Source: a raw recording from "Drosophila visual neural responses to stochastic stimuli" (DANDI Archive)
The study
The authors image neurons of the motion-detection circuit in the optic lobe of living fruit flies during visual stimulation. They alter ion channel expression in single cell types to ask how the timing of excitatory and inhibitory inputs relates to the speed tuning of the direction-selective T4 and T5 cells.

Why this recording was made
It is one of many, from flies with and without a manipulation, used to measure the responses of each cell type. This female carries RNAi against the calcium channel cacophony in CT1, an inhibitory amacrine cell; other files are controls. One grey panel shows two-photon fluorescence (930 nm excitation) of CT1 terminals in the lobula expressing GCaMP6f, brighter when calcium rises. The clip is an excerpt of about 60 s (195 frames, about 0.31 s apart, each averaging 4 raw frames, so faster changes are blurred). Times assume 13 Hz; the series header says 3 Hz, taken to be an error. The stimulus during the clip is not stored. Stripes or uniform background flicker are probably stray stimulus light. Frames appear already motion-corrected, which can leave black margins and jumps; bleaching is not corrected. Light smoothing, fixed contrast, 2x enlargement; scale not recorded; orientation may be rotated or mirrored.

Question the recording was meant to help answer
How does calcium in CT1 lobula terminals vary over time during visual stimulation when cacophony is targeted by RNAi?

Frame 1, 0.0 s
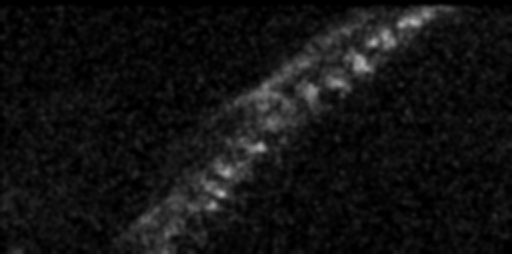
The cell here is CT1, a wide-field amacrine neuron, thought from anatomy to be a single cell per optic lobe, with a terminal in nearly every column of the medulla and lobula. Its lobula terminals lie in the first layer, where they contact T5 dendrites, which detect moving dark edges. Other work shows that Tm9 and Tm1 drive these terminals, that they respond to light decrements, and that thin connecting neurites isolate them electrically, so each acts almost as a local GABAergic unit. Depolarisation opens voltage-gated calcium channels, and the calcium that enters drives transmitter release and brightens GCaMP6f. Cacophony is the pore-forming subunit of the fly's Cav2 channel, so knocking it down might weaken, slow or reshape these signals, and with them the inhibition reaching T5. How effective the knockdown is cannot be judged here.

In this frame the terminals form a row of separate clumps along the curved layer, as expected for one terminal per column. Fainter strands along one edge and an arch near the middle are probably connecting neurites. The terminals differ in brightness, but a single frame cannot separate calcium from indicator amount or focal depth. The overall dim signal fits modest resting calcium, with no layer-wide response evident.

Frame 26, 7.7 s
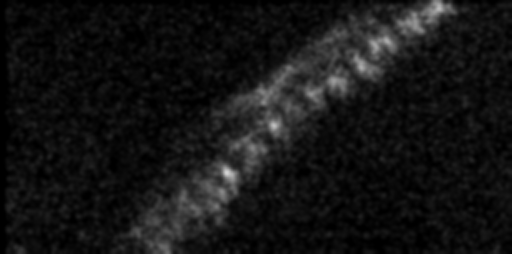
CT1's terminals give no clear layer-wide calcium response over these 7.7 s, although the fly was probably being shown something for much of it. The background outside the layer flickers from about 0.6 to 5.2 s and then goes quiet, as stray stimulus light would. The terminals gain only about 15% in the first 1.2 s, as the tissue settles into the field, and then vary modestly without a shared rise and decay. The clearest local change is in a terminal beneath the mid-layer arch: it is compact and bright at about 2.5 and 3.7 s, weaker and more diffuse by 5.2 to 6.5 s, and bright again now, while its neighbours do not follow.

Independent calcium entry could produce this, given the electrical isolation described earlier. However, the arch is clear when this terminal is dim and fades when it is bright, so the brain has probably moved slightly in depth, which in-plane alignment cannot correct. The lack of a shared response is not evidence that the cacophony knockdown worked: this stimulus may simply drive CT1 weakly, or drive its columns at different times, so that they cancel in the layer as a whole.

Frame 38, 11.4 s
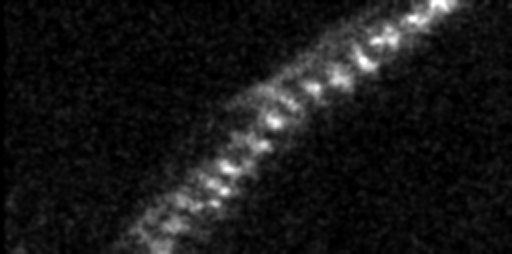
CT1's terminals now show the first shared calcium rise of the clip, probably because visual input has depolarised many columns at nearly the same time. Until about 10.2 s they only fluctuate. The background flicker, quiet since about 5.5 s, resumes at about 11 s, and the terminals begin to rise in the same few hundred milliseconds. Terminals all along the layer reach half of their gain within one or two frames, at 11.1 to 11.4 s, including the mid-layer one that earlier changed alone; by 11.4 s the layer is about 50% above its earlier level. The dark surroundings flicker but show no matching sustained rise, which argues against stray light as the source.

Given the electrical isolation described earlier, parallel drive from Tm9 and Tm1 across columns is more likely than a signal spreading through CT1. The neurite strands brighten little, as expected if calcium enters mainly at the terminals. The tissue also begins to shift sideways now, so the fly may be moving, and a depth change could add to the rise.

If this is calcium entry, the RNAi has not abolished it: residual cacophony or other calcium channels could carry it. Without a matched control, whether it is weakened or slowed remains open.

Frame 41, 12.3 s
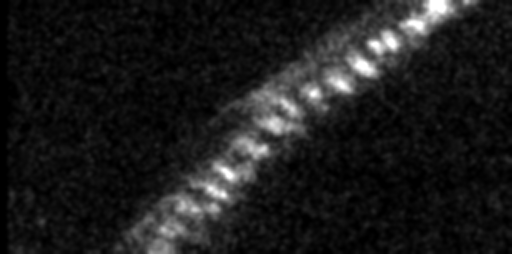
CT1's terminals hold their raised calcium and, toward the brighter end of the layer, add to it, so the drive has probably not ended. There, several terminals brighten unevenly from 11.4 to 12.3 s; one that was a faint, broad patch is now bright and elongated across the layer. Terminals toward the other end change less, and none shows a clear decay.

GCaMP6f usually fades within a few hundred milliseconds once calcium is cleared, so a signal held for about 0.9 s suggests continuing entry. Tm9, whose responses are known to be sustained, could supply such drive. Slower clearance or repeated brief inputs could look the same at this frame rate.

The tissue is still shifting in depth: the neurite strands sharpen at 12.0 s and blur again, while the mid-layer terminal loses its compact shape. Single-terminal differences are therefore weak evidence of local calcium, but the shared elevation persists through these shifts, which supports a real response.

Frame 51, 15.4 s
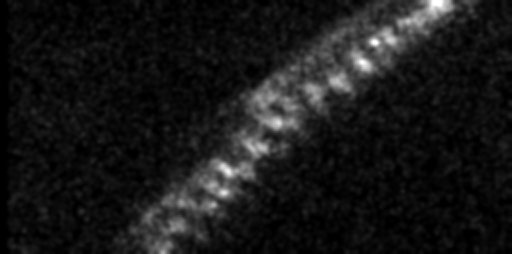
CT1's terminals build their shared calcium rise to a peak and are now losing it, probably because the drive that depolarised them has weakened and clearance has overtaken entry. After a brief dip at 12.6 s the layer climbs to its highest level at about 13.5 s, some 85 to 90% above the pre-response level. It then falls steadily from about 14 s, to roughly half of that gain at 15.4 s, in terminals all along the layer.

The background flicker lasts until about 15.5 s, so the terminals start to decline while the stimulus is probably still on. CT1 or its Tm inputs may adapt, or the effective part of the stimulus may end early. The elevation lasts roughly 4 s at half height, too long for one brief input with GCaMP6f, and the fall is slower than the indicator alone would give, which suggests that the drive or the calcium itself declines gradually. Bleaching would not reverse a rise in this way.

The tissue is displaced sideways while the signal is high and moves back as it falls, so the fly was probably moving. A depth change could alter single terminals, as when the neurite strands sharpen at 14.5 s. It is a weak explanation for the whole response, because the terminals nearly double while the strands gain much less. Whether the knockdown shapes this time course cannot be judged without controls.

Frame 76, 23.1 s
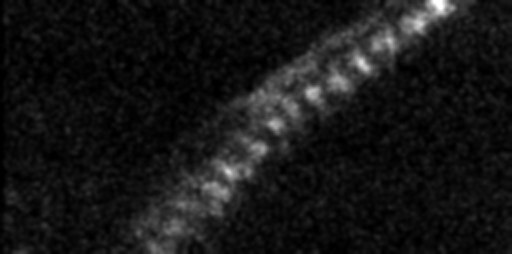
CT1's terminals continue to lose calcium and come back only partway, so the large response has a long tail. The layer is about 43% above its pre-response level at 15.4 s, 27% at 16.5 s, 15% at 20 s and still about 13% now. Fast clearance therefore gives way to a slow phase lasting several seconds. Calcium still being buffered or exported, or a weak residual drive, could sustain it; a small lasting change of plane is also possible.

The background flicker resumes at about 20 to 21 s, so another stimulus has probably begun, yet no comparable rise follows. The terminals brighten briefly at 21.2 s, by less than a tenth, which is within their ordinary variation. Whatever is shown now drives CT1 far less than what was shown at 11 s, or the fly is in a different state.

Movement explains much of the remaining variation. At 19.1 s much of the layer dims and blurs, then terminals and neurite strands sharpen together by 21.8 s; shared calcium entry should favour the terminals. The arch, clear at 16.6 and 20.6 s, fades at 19.1 and 23.1 s while the terminal beneath it becomes compact, supporting the earlier depth-shift explanation. None of this isolates cacophony's contribution.

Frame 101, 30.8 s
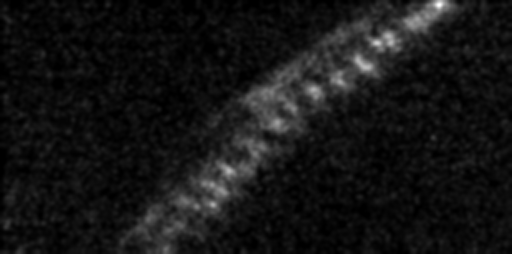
CT1's terminals finish the slow decline from the 11 to 15 s response: the layer is within a few per cent of its pre-response level by about 26 s and stays there. Entry and clearance now appear balanced, and the return almost to the starting level means that bleaching has taken little of the signal.

The background flicker continues until about 26 s and then stops, so a stimulus was probably on for the first part of this interval without producing another large shared rise. The earlier response therefore needed something beyond the presence of any stimulus: a particular pattern or speed, or a state of the fly such as the movement that accompanied it.

Single terminals still vary without a shared time course. The compact mid-layer terminal is diffuse and dim at 28.3 s, clearer at 29.5 s and weaker again now, while a terminal farther toward the brighter end is strong at 28.3 s. Asynchronous local calcium entry would fit CT1's electrical isolation. However, the neurite strands become more continuous at 24.3 and 28.3 s, and several terminals change shape as well as brightness, so continuing depth shifts are at least as likely. Nothing here is specific to cacophony.

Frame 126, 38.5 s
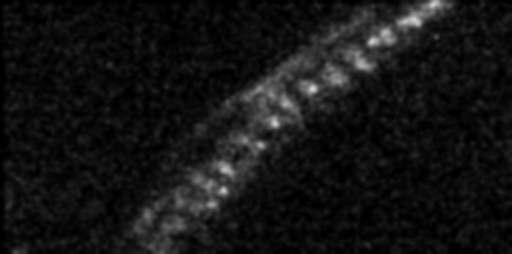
CT1's terminals probably give a second shared calcium rise, much smaller and briefer than the one at 11 to 15 s. The background flicker resumes at about 31 s, and from 31.4 to 32.0 s the layer as a whole gains about 15%, roughly a fifth of the first rise. It stays up until about 33 s and is back near its earlier level by 34.5 s, although the flicker continues to about 35 s. The start just after flicker onset suggests a visual drive reaching many columns in parallel, either weak or averaging out across them.

The gain is uneven: the mid-layer terminal, its neighbours toward the brighter end and several toward the other end rise most, while some terminals barely change. Unlike in the first response, the neurite strands brighten about as much as the terminals, and the terminals become compact at 32.0 s, so a change of plane could account for part or all of it. By 38.5 s several terminals are compact again without regaining that brightness, which favours at least some real calcium. The arch-like process then reappears beside the mid-layer terminals, suggesting another depth shift.

If real, this response shows that calcium entry can recur despite the cacophony RNAi. Its small size could reflect a different stimulus, so it does not reveal an effect of the knockdown.

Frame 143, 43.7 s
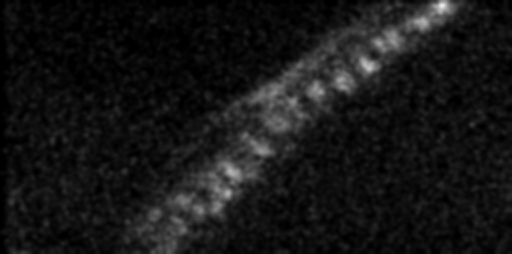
CT1's terminals stay at their low calcium level until about 41 s and then give another small shared rise, of about the same size as the one at 31 to 33 s. The background flicker resumes at about 41.2 s, and the layer gains about 12%, most clearly at 42.8 s, before easing back by 43.7 s. Terminals at both ends take part while the neurite strands do not brighten, which favours weak calcium entry driven in many columns by the new stimulus over focus alone. The change is only slightly larger than the layer's ordinary drift, so it remains a probable response.

Together with the weak rise at 31 s, it suggests that CT1 answers these stimuli far less than the one at 11 s, because their pattern, speed or contrast differs or because the fly's state does.

The mid-layer terminal goes from compact at 38.5 s to broad and faint at 43.7 s, while the next terminals toward the brighter end stay distinct. Falling local calcium would dim it but would not by itself spread its outline, so a depth shift is the likelier cause. The arch beside it also fades now, so arch and terminal do not always alternate as they did earlier, and the plane probably shifts in more than one way. Cacophony's contribution stays unresolved.

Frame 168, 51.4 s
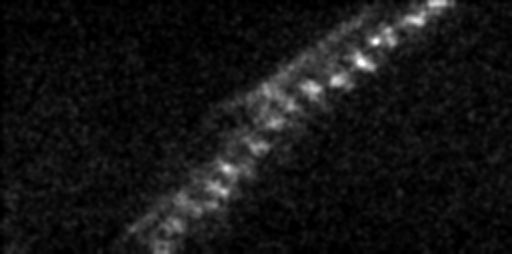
CT1's terminals settle back to their low calcium level and may be starting another rise by 51.4 s. The background flicker stops at about 46 s, so no stimulus is probably on between then and about 51 s, and the layer stays near the level it had before the first response. At 51.4 s terminals at both ends and from mid-layer outward are clearly stronger than at 50.2 s, while the neurite strand beside them is fainter than at 48.9 s. Calcium entry driven by input to many columns would give that selectivity.

The rise rests on one sampled moment, however. Measured over its whole width the layer gains only about 14%, and the terminals also sharpen as a strand along the edge reappears, so a depth shift could account for much of it.

Before that, changes follow focus: at 48.9 s terminals and strand sharpen together, and at 50.2 s both blur. The mid-layer terminal is compact again from 44.9 to 48.9 s, diffuse at 50.2 s and partly compact now, which further supports tissue movement. Only persistence of the brightening would establish a response, and none of this isolates cacophony's contribution.

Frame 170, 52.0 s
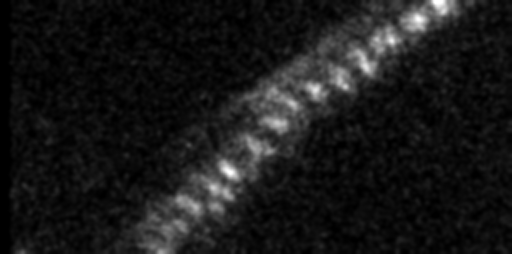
CT1's terminals are entering a third shared calcium rise, now about half again above their earlier level across the whole layer. The background flicker resumes at 51.7 s, so a new stimulus has probably just begun, and parallel visual drive to many columns would make entry outpace clearance in this way. The summed signal of the layer climbs at every step from 51.1 to 52.0 s, even though at 51.7 s several terminals toward the brighter end are broader and no brighter at their peaks. By 52.0 s terminals at both ends and in mid-layer are stronger.

The tissue moves sideways at the same moment, as the wider alignment margin shows. The terminals change from compact clumps to shapes stretched across the layer, and the edge strand toward the dimmer end dissolves. Calcium entry would not reshape terminals this way, so smear or a new plane distorts each one. Smear spreads light without adding any, however, so it cannot explain a gain in the whole layer. The first response was also accompanied by such a displacement, so the fly may move when this stimulus appears, or its movement may change how strongly CT1 is driven. Cacophony's contribution remains unresolved.

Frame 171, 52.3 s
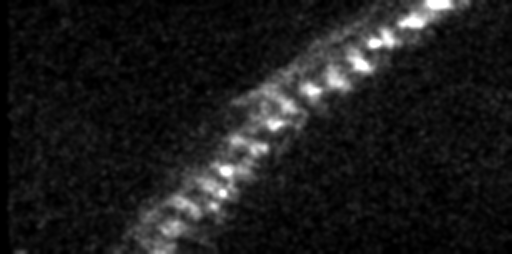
CT1's terminals now carry a clear third shared calcium response: within the 0.3 s since 52.0 s the layer has risen from about half to about 70% above its level before 51 s. Terminals along the whole row gain together, those toward the dimmer end by roughly 15 to 50% over 52.0 s and those from mid-layer toward the brighter end by a similar proportion, and several keep a broad bright area, so sharper focus alone does not explain the gain. The edge strand becomes clearer but brightens much less, as expected if calcium enters mainly at the terminals.

The tissue also seems steadier. Terminals that were stretched in a similar direction are compact again, and the arch reappears beside a bright mid-layer terminal. That quick recovery suggests the stretching was at least partly smear from movement during frame averaging. Smear would have lowered peaks at 52.0 s, so part of the increase in individual terminals is recovered sharpness, but the layer-wide gain requires more calcium. Columns this widely spaced rising together fit a visual input shared across the field better than spread through CT1's thin neurites. Cacophony's contribution remains unresolved.

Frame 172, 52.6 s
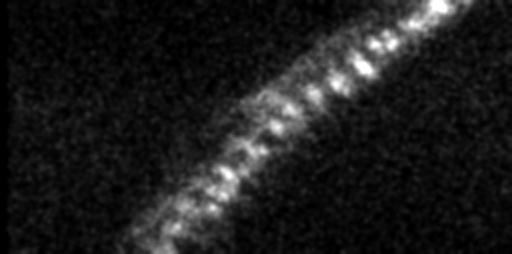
CT1's terminals hold the raised calcium reached at 52.3 s: the layer as a whole is as bright or slightly brighter, so entry and clearance are close to matched at a high level. Individual peaks nevertheless fall in several terminals, including the mid-layer one, the second one beyond it toward the brighter end, and some near that end. Between them, one terminal stays strong and its neighbour on the mid-layer side gains a brighter core. If the shared drive had simply stopped, clearance should have dimmed them together. Columns losing their input at different times could produce the unevenness, given CT1's electrical isolation.

Movement is the likelier cause of much of the difference. The arch and edge strand blur into haze as the terminals change outline, and a pair near the brighter end now shows three spots. Calcium leaving the terminals would not rearrange these structures. The response is a plateau rather than a peak so far, and cacophony's contribution stays unresolved.

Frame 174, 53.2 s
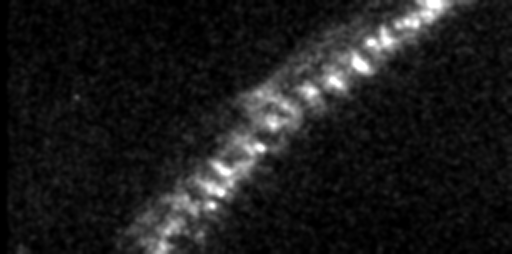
CT1's terminals probably still hold raised calcium, since no shared decline follows the uneven dimming at 52.6 s. Toward the brighter end, the strongest terminal and its neighbours stay bright, while several terminals from mid-layer toward the dimmer end change little at 52.9 s and then gain brighter cores by 53.2 s. If the elevation since 51.4 s is calcium, nearly 2 s without a common decay suggests continuing or repeated entry, because one brief input should already be fading with GCaMP6f.

The late gain is not clearly new entry. Those terminals become narrow and crisp as they brighten, as a shift in depth or less smear would produce. Beside the mid-layer terminal, the neighbour toward the brighter end loses its clump and gives way to a thin process continuous with the arch, which now curves around the mid-layer terminal. Calcium loss could dim that neighbour but would not expose this process, so the plane has probably moved again. Cacophony's contribution remains unresolved.

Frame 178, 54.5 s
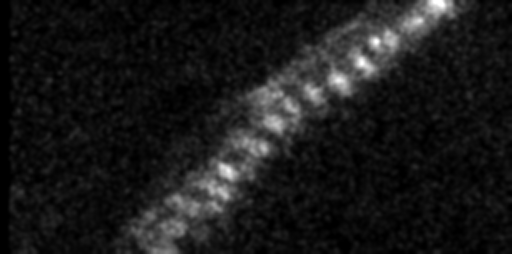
CT1's terminals are now losing the third shared calcium rise, as clearance overtakes entry. Mid-layer terminals soften at 53.5 s and partly recover at 53.8 s, and the layer as a whole holds near its peak until about then. Terminals along most of the layer are weaker by 54.5 s, including those toward the brighter end; the strongest one there holds until 54.2 s before falling. About two thirds of the gain still remains at 54.5 s, so this is the start of the decay and not its end.

The background is still flickering, so the decline probably begins before the stimulus ends, as it did in the first response. The repeat suggests that CT1 or its Tm inputs adapt, or that the effective part of the stimulus lasts only about 2 to 3 s.

Blur contributes, since several terminals are broader at 54.5 s. At 54.2 s, however, the thin processes by the arch are crisp while many terminals have already dimmed. The tissue also stays displaced while the signal falls, which favours a real calcium decline over a return to the old plane. The neighbour that lost its clump at 53.2 s regains a compact core by 53.8 s, supporting a transient plane shift there. Cacophony's contribution remains unresolved.

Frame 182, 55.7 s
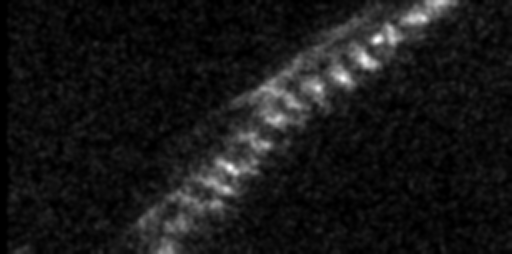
CT1's terminals keep losing the calcium of the third shared response, from about 60% above the earlier level at 54.5 s to about 43% at 55.1 s and 34% now. Clearance exceeds entry throughout, with a time constant of about 1.5 s, close to the first decay and slower than GCaMP6f alone would impose. The drive or the calcium itself is therefore probably withdrawing gradually. At 55.7 s the terminals are crisp and the edge strand has sharpened into a nearly continuous process, yet most terminals are no brighter than when they were blurred, so falling calcium and not blur explains the decline. At 54.8 s the tissue was still as displaced as at the peak, which argues the same way.

Single terminals still fluctuate. One toward the brighter end is broad and dim at 54.8 s, compact and bright at 55.1 s, then weaker and elongated at 55.4 s, while its outer neighbour stays bright throughout. Electrically isolated terminals could do this independently, but the change of outline makes movement or a depth shift likelier.

The decline shows that clearance still works after a response lasting a few seconds; it does not reveal how the cacophony knockdown affects entry.

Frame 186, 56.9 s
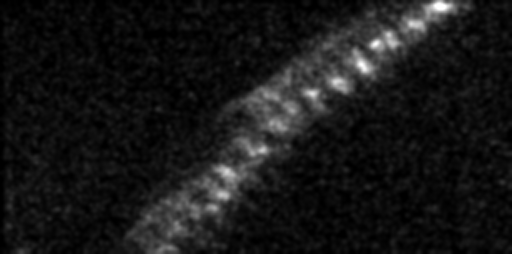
CT1's terminals pause about 30% above the level they had before the third response, with no new shared rise. The fast part of the decay is over, and what remains resembles the slow tail of the first response, in which calcium took several more seconds to return. The background flicker fades at about 56 s, so the stimulus has probably ended; slow clearance, or a weak drive outlasting it, could hold calcium up.

The variation on top of this is mostly mechanical. At 56.0 and 56.3 s the edge strand dissolves into haze while many terminals broaden and dim; at 56.6 s terminals and strand partly sharpen together. By 56.9 s the strand is hazy again and the mid-layer terminal diffuse, yet several terminals toward the brighter end remain compact, so different parts of the layer probably leave the imaging plane at different times. One of these keeps a bright core at 56.3 s while its neighbours blur. Local calcium entry could do that, but its outline also narrows, so a depth shift is at least as likely. Nothing here isolates cacophony's contribution.

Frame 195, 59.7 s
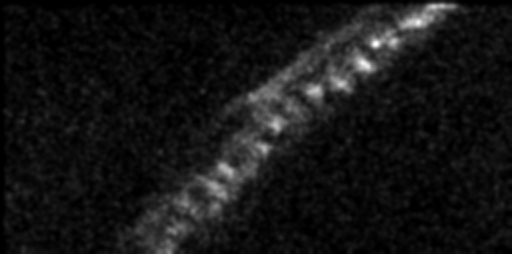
CT1's terminals end the clip still coming down slowly, from about 30% above the pre-response level at 56.9 s to just under 20% now, with no further shared rise. Entry and clearance are close to balance, but the third response, like the first, leaves a tail of several seconds. At 59.7 s the edge strand sharpens into a continuous process and several terminals are compact, yet the layer as a whole is not brighter. This again supports reading the decline as falling calcium rather than blur.

The remaining variation is mostly mechanical. At 59.1 s a thin process curves around a dim mid-layer terminal; by 59.7 s it has faded and the terminal is compact, as a depth shift would produce. The terminal at the brighter end loses its clump beside the alignment margin, so its dimming is not safe evidence of calcium loss.

Over the minute, two clear and two probable small rises, each near the start of a bout of background flicker, suggest that CT1 terminals can still admit and clear calcium under cacophony RNAi. The two large ones are alike in size and course. Whether these responses are smaller or slower than normal needs matched controls and the identity of each stimulus.

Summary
CT1 places a terminal in nearly every lobula column (PMC6338461). Other work shows that Tm9 is its main input there, with Tm1, that its lobula terminals respond locally to light decrements (PMC8371135), and that thin neurites isolate them electrically. Calcium entering a depolarised terminal promotes inhibitory transmitter release near T5 dendrites and brightens GCaMP6f.

In this movie the background flickers in bouts of about 5 s that recur every 10 s or so, starting near 0.6, 11, 21, 31, 41 and 51.7 s. These are probably stray light from the stimulus. CT1 answered two of the six bouts strongly. In each, terminals all along the layer rose almost together as the flicker began. The layer reached about 85 to 90% above baseline near 13.5 and 53.2 s, began to fall before the flicker ended, and decayed with a time constant of about 1.5 s followed by a tail of several seconds. The first tail was gone by about 26 s; the second remained just under 20% above baseline at the end. The bouts at 31 and 41 s brought probable small rises of about 12 to 15%, and those at 0.6 and 21 s none clearly above the usual variation. Parallel visual drive, with entry outpacing clearance, could explain the large rises.

Depth shifts altered single terminals throughout, and the tissue was displaced sideways during both large rises. Focus alone is a weak explanation for them, because terminals gained about 80 to 90% and the neurite strands only 10 to 30%, and because the signal was already falling at 54.5 to 54.8 s while the tissue was still displaced.

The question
This movie answers partly. It describes how calcium varied in this fly, but not how cacophony RNAi changed it. Terminals alternated between low periods and two clear, similar responses, with two probable small ones. The best evidence is 10.2 to 15.4 s and 51.4 to 55.7 s, with a weaker case at 30.8 to 34.5 s and 41.2 to 43.7 s. Calcium entry was therefore probably not abolished. Stimulus bouts can be timed roughly from the flicker, but their content is unknown. Clips from three control flies and two other RNAi flies of the same series contain flicker bouts too, yet none shows a rise of this size locked to them. Stimuli, imaging planes and movement are not matched, so this does not mean that knockdown strengthens CT1. Amplitude, speed and cacophony's contribution cannot be judged without matched stimuli and a measure of knockdown.

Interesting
1. Both large rises coincide with a flicker bout and with a sideways displacement of the tissue, whereas the other bouts bring neither a large rise nor a comparable lasting displacement. The stimulus in those two bouts may drive CT1 and also make the fly move, or the fly's movement may accompany a state that alters CT1's drive. Octopamine signalling, which mimics an active state, is known to change Tm9 responses, though it lowers those to decrements (PMC8371135). The coincidence is fairly certain, the cause is not. Test with a calcium-insensitive second fluorophore, behavioural tracking and known, repeated stimuli.

2. Terminals brighten far more than the neurite strands in both large responses. Calcium entry or its triggers may be concentrated at terminals. Confidence is moderate, because strands also leave focus and collect light from their surroundings. At 32.0 s the strands brighten as much as the terminals, so that rise is less secure. Test with ratiometric imaging, tagged calcium channels and single-column stimulation.

3. The two large responses share their size, their decline before the flicker ends and their slow tail, and they are four bouts apart. The same stimulus may have returned in a repeating set, which would fit the weak answers to the bouts between them. This is a guess. Test against the stimulus log and by counting whether strong responses recur every fourth bout through the full recording.

